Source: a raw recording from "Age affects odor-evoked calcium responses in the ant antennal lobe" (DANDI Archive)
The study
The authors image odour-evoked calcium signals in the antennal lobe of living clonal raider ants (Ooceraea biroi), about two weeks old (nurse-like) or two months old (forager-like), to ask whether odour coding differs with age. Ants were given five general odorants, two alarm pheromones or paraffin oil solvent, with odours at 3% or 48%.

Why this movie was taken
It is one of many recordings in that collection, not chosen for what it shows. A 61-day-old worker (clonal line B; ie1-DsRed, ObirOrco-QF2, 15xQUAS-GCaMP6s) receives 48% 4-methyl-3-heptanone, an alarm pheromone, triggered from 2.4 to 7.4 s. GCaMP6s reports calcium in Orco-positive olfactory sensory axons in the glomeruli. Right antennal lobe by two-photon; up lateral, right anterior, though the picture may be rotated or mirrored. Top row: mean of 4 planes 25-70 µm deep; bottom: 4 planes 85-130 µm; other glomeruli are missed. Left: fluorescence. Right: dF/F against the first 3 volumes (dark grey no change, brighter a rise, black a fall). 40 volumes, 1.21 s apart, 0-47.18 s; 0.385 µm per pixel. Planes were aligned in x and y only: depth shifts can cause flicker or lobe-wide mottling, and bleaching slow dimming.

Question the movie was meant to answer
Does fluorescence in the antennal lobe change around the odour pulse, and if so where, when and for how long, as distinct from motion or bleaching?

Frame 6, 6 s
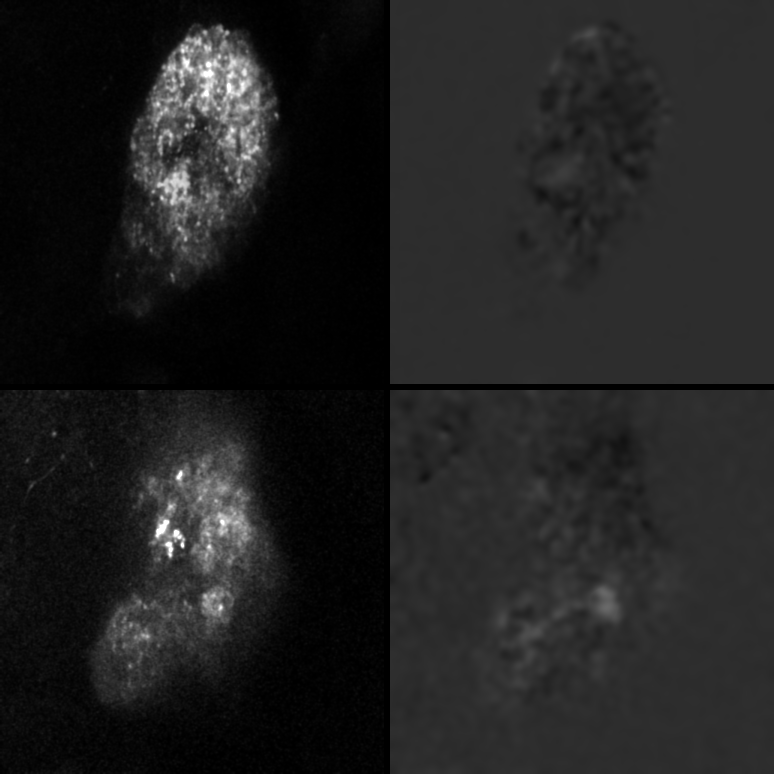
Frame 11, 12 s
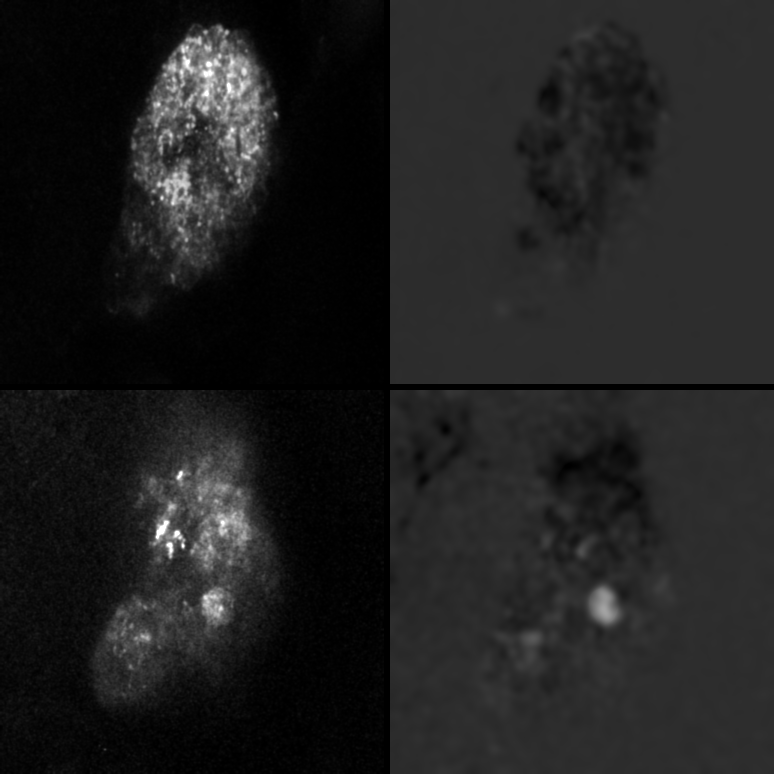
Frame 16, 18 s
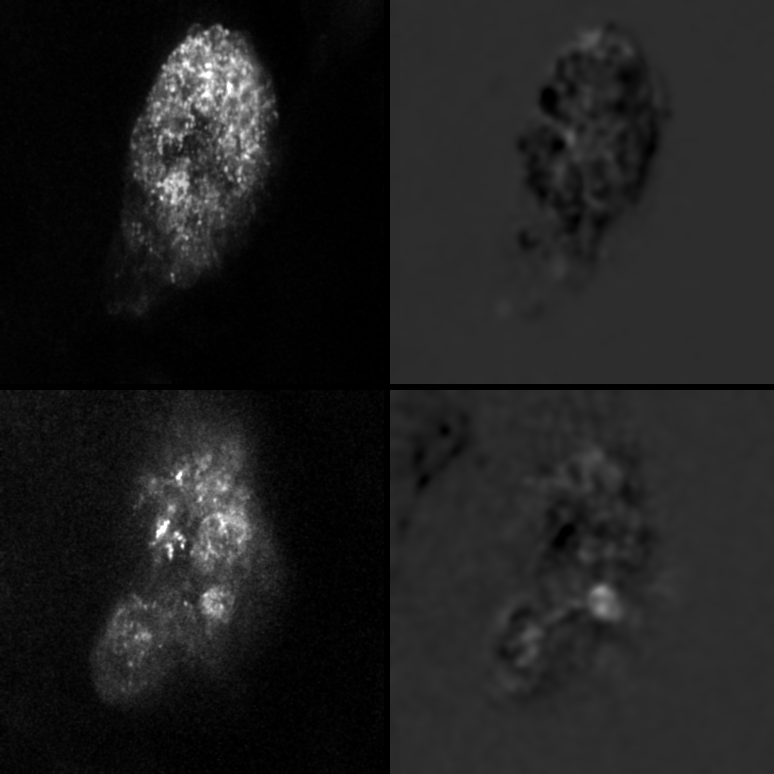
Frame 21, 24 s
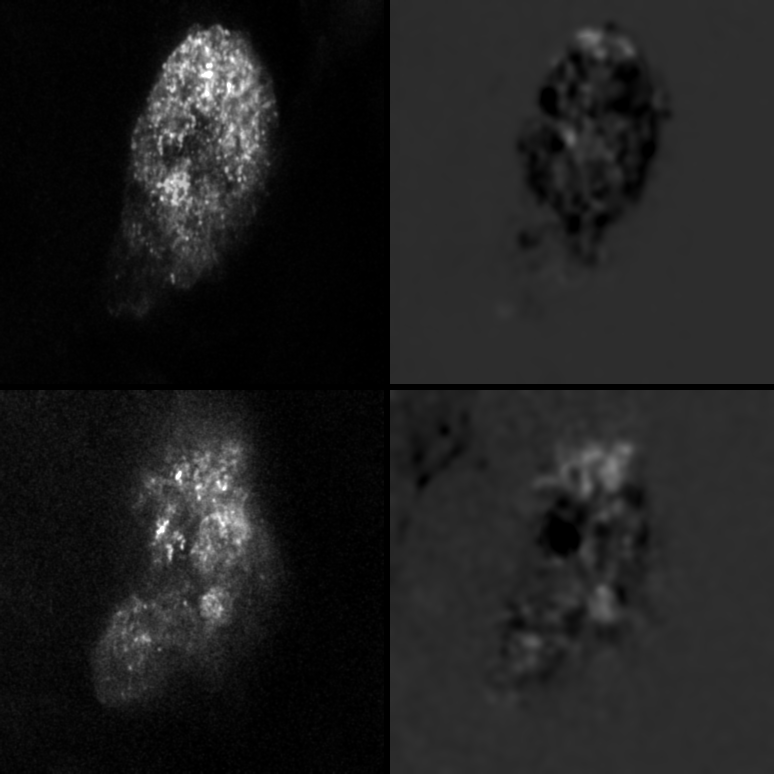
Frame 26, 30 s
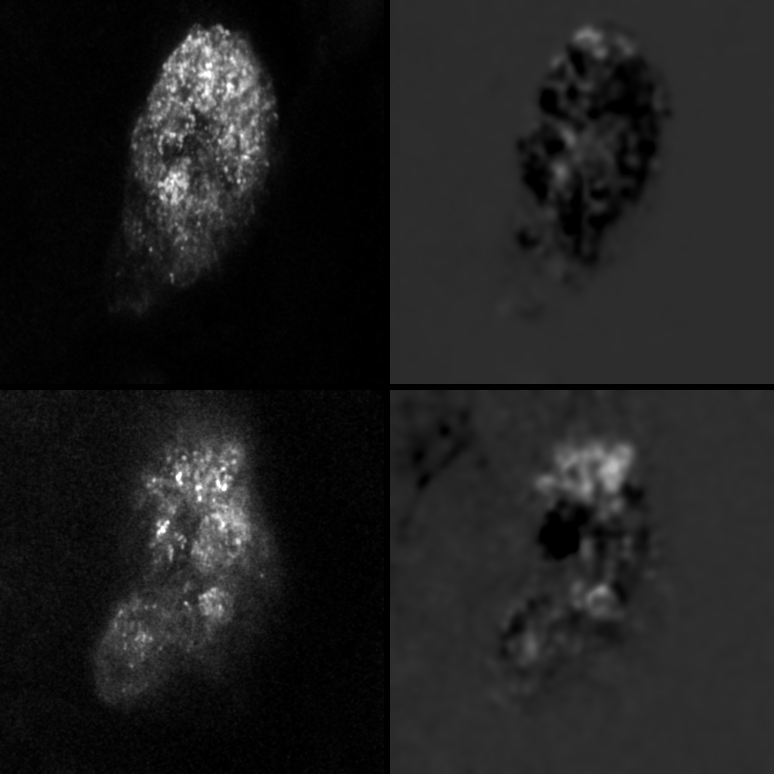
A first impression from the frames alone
One compact glomerulus responds slowly to the alarm pheromone and outlasts the pulse. The glomerulus starts rising at about 5 s, peaks near 50% dF/F at about 12 s, almost 5 s after the trigger ends, and is near baseline by 25 to 30 s. At 8 to 12 s and 17 s it is strongly raised while the lateral axons and shallow lobe keep their resting texture. The shape and timing fit calcium in one class of Orco-positive terminals. GCaMP6s decay alone does not explain a rise that continues after the trigger. Lingering odour, sustained sensory firing or slow calcium clearance are guesses.

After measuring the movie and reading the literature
Alarm odour excites one small glomerulus beyond pulse
In one old ant's smell centre, a small cluster of sensory nerve endings brightens by about half after an alarm pheromone puff and takes 10-20 seconds to fall by half; this is real, but the authors' own analysis expects responses this late and leftover odour could explain it.

Clonal raider ants have roughly 500 glomeruli, and alarm pheromone excites only a few. In this 61-day-old worker, one small round glomerulus in the deep planes clearly responds to 4-methyl-3-heptanone. Fluorescence rises from frame 5 (4.8 s), reaches +52% at 12.1 s and then falls, while the surrounding ring stays within -5 to +8% up to frame 14. It is about 10 SD outside 185 other positions in the lobe, whose largest excursion is 19%. The observation is real.

What could not be tested comes first: no solvent movie, no odour trace at the antenna, and only averages of four planes, so no true 3D correction. The cause of the persistence is untested.

Two details change. The rest of the lobe is not quiet, with flickering lateral axons and general dimming. And the tail depends on correction: half-peak is at 24 s raw but 29 s relative to the ring, where about +28% remains at 25-30 s. Weaker companion spots may exist.

Motion is a poor explanation for the rise. Local registration leaves it unchanged, and nearby texture is preserved (0.94, against 0.12 in a true motion frame). It recurs in the one repeat trial, though weaker (raw +16%, ratio +31%) and with a damaged baseline. With isopropanol in the same ant the raw ROI drifts up to +18%, but so does its ring, leaving no local rise. Against me, three shared components fit 84% of the ratio trace, and one other site reaches +38% with isopropanol. Two of two other old ants show compact, longer responses to this odour, homology unproven.

Why it lasts is open. Isopropanol-driven fibres in this ant start at 4.8 s, peak by 8.5 s and decay with a time constant of 4-6 s. That implies a 1-2 s rig lag, shrinking the apparent delay; in the other two ants the rise has nearly levelled by 8.5 s. Indicator decay alone fits poorly. But a different, volatile odour cannot show how long the ketone lingers. Tubing adsorption can sustain moth responses; fly receptor axons can hold calcium for tens of seconds. Both remain, about equally.

The source paper treats this timing as ordinary: baseline ends at frame 5, the peak window is frames 9-14, and the Figure 3 caption describes time series for alarm-sensitive glomeruli at this dose and age. I could not see the figures or name this glomerulus.

Verdict: a sound example of a response the paper very likely plots. Only intrinsic persistence would be new, and nothing here shows it.

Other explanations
1. Depth motion, projection or averaging. The mean of 4 planes could let a bright structure slide into a plane; bleaching and drift also shape the tail. For: strong motion in this ant; three components from other ROIs, one slow, fit 84% of the ratio variance (flexible enough to absorb real responses); in the isopropanol movie one other site reaches +38%, so values that size can occur elsewhere, though that odour also evokes broad responses there. Against: local registration changes nothing, texture kept, same site in a repeat, not in isopropanol. About 8% for the rise; higher for tail length.
2. Residual odour. For: 48% ketone; no odour measurement in the passages read; moth work shows tubing adsorption makes sustained pheromone responses. Against, weakly: spots with earlier peaks in the same movies, which low-affinity receptors would also give. About 50%.
3. Intrinsic persistence (continued firing, receptor sensitisation, store calcium). For: fly precedent. Not tested here. About 40%.
4. GCaMP6s decay alone. Against: signal rises from +33% (frame 8) to +50% (frames 9-13); the fibres decay with tau 4-6 s, against 13 s raw or 32 s ratio here. The comparison is with different fibres and odour. Under 5%.
5. Arousal or air-puff response. Against: no local rise with isopropanol (1 trial). Solvent not available. About 5%.

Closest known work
PMC11265976 (opened): nearest. Same dataset, odour, dose and age; per-glomerulus time series plotted by caption. Left as new: only an explicit statement of a long 4-methyl-3-heptanone tail, which the plotted curves may already show.
PMC3226658 (opened): 5 s odours give fly receptor-axon calcium responses of about 40-90 s with a delayed store-dependent component; closest in duration, differs in species, odours and sensor.
PMC5960692 (opened): fly receptor axons show prolonged responses after near-rectangular pulses; most positive ones fall rapidly after offset and reach baseline within the 20 s recording.
PMC2841603 (opened): carpenter ant projection neurons; some maxima after stimulus end and slow return over seconds; 1 s stimuli, different cell type.
PMC11449909 (opened): moth receptor neurons; much sustained pheromone firing attributed to tubing adsorption, some long activity remains.
PMC10334690 (number recalled from memory for the earlier clonal raider ant imaging paper; not in the open collection): not read, not verified.

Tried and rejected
Single-glomerulus uniqueness: weaker companions may exist. Fixed 5 s boxcar fit: worse residual for raw data (0.061 vs 0.049) and time constants at bounds, so no rise time quoted. Free fits in the repeat and other ants are unstable (some parameters at limits). Ring normalisation assumes equal bleaching; raw and ratio half-times differ (24 vs 29 s here; 21 vs 41 s in other6). Shared-component regression removes the response too; counted against, though over-flexible. Change-versus-baseline texture inside the glomerulus is weak (r=0.24, falling to -0.25 later), which does not favour simple scaling of resting fluorescence. In other2, a second long-lasting shallow spot has large dropouts in motion frames, so was not counted. Isopropanol fibres used only as a timing clock.

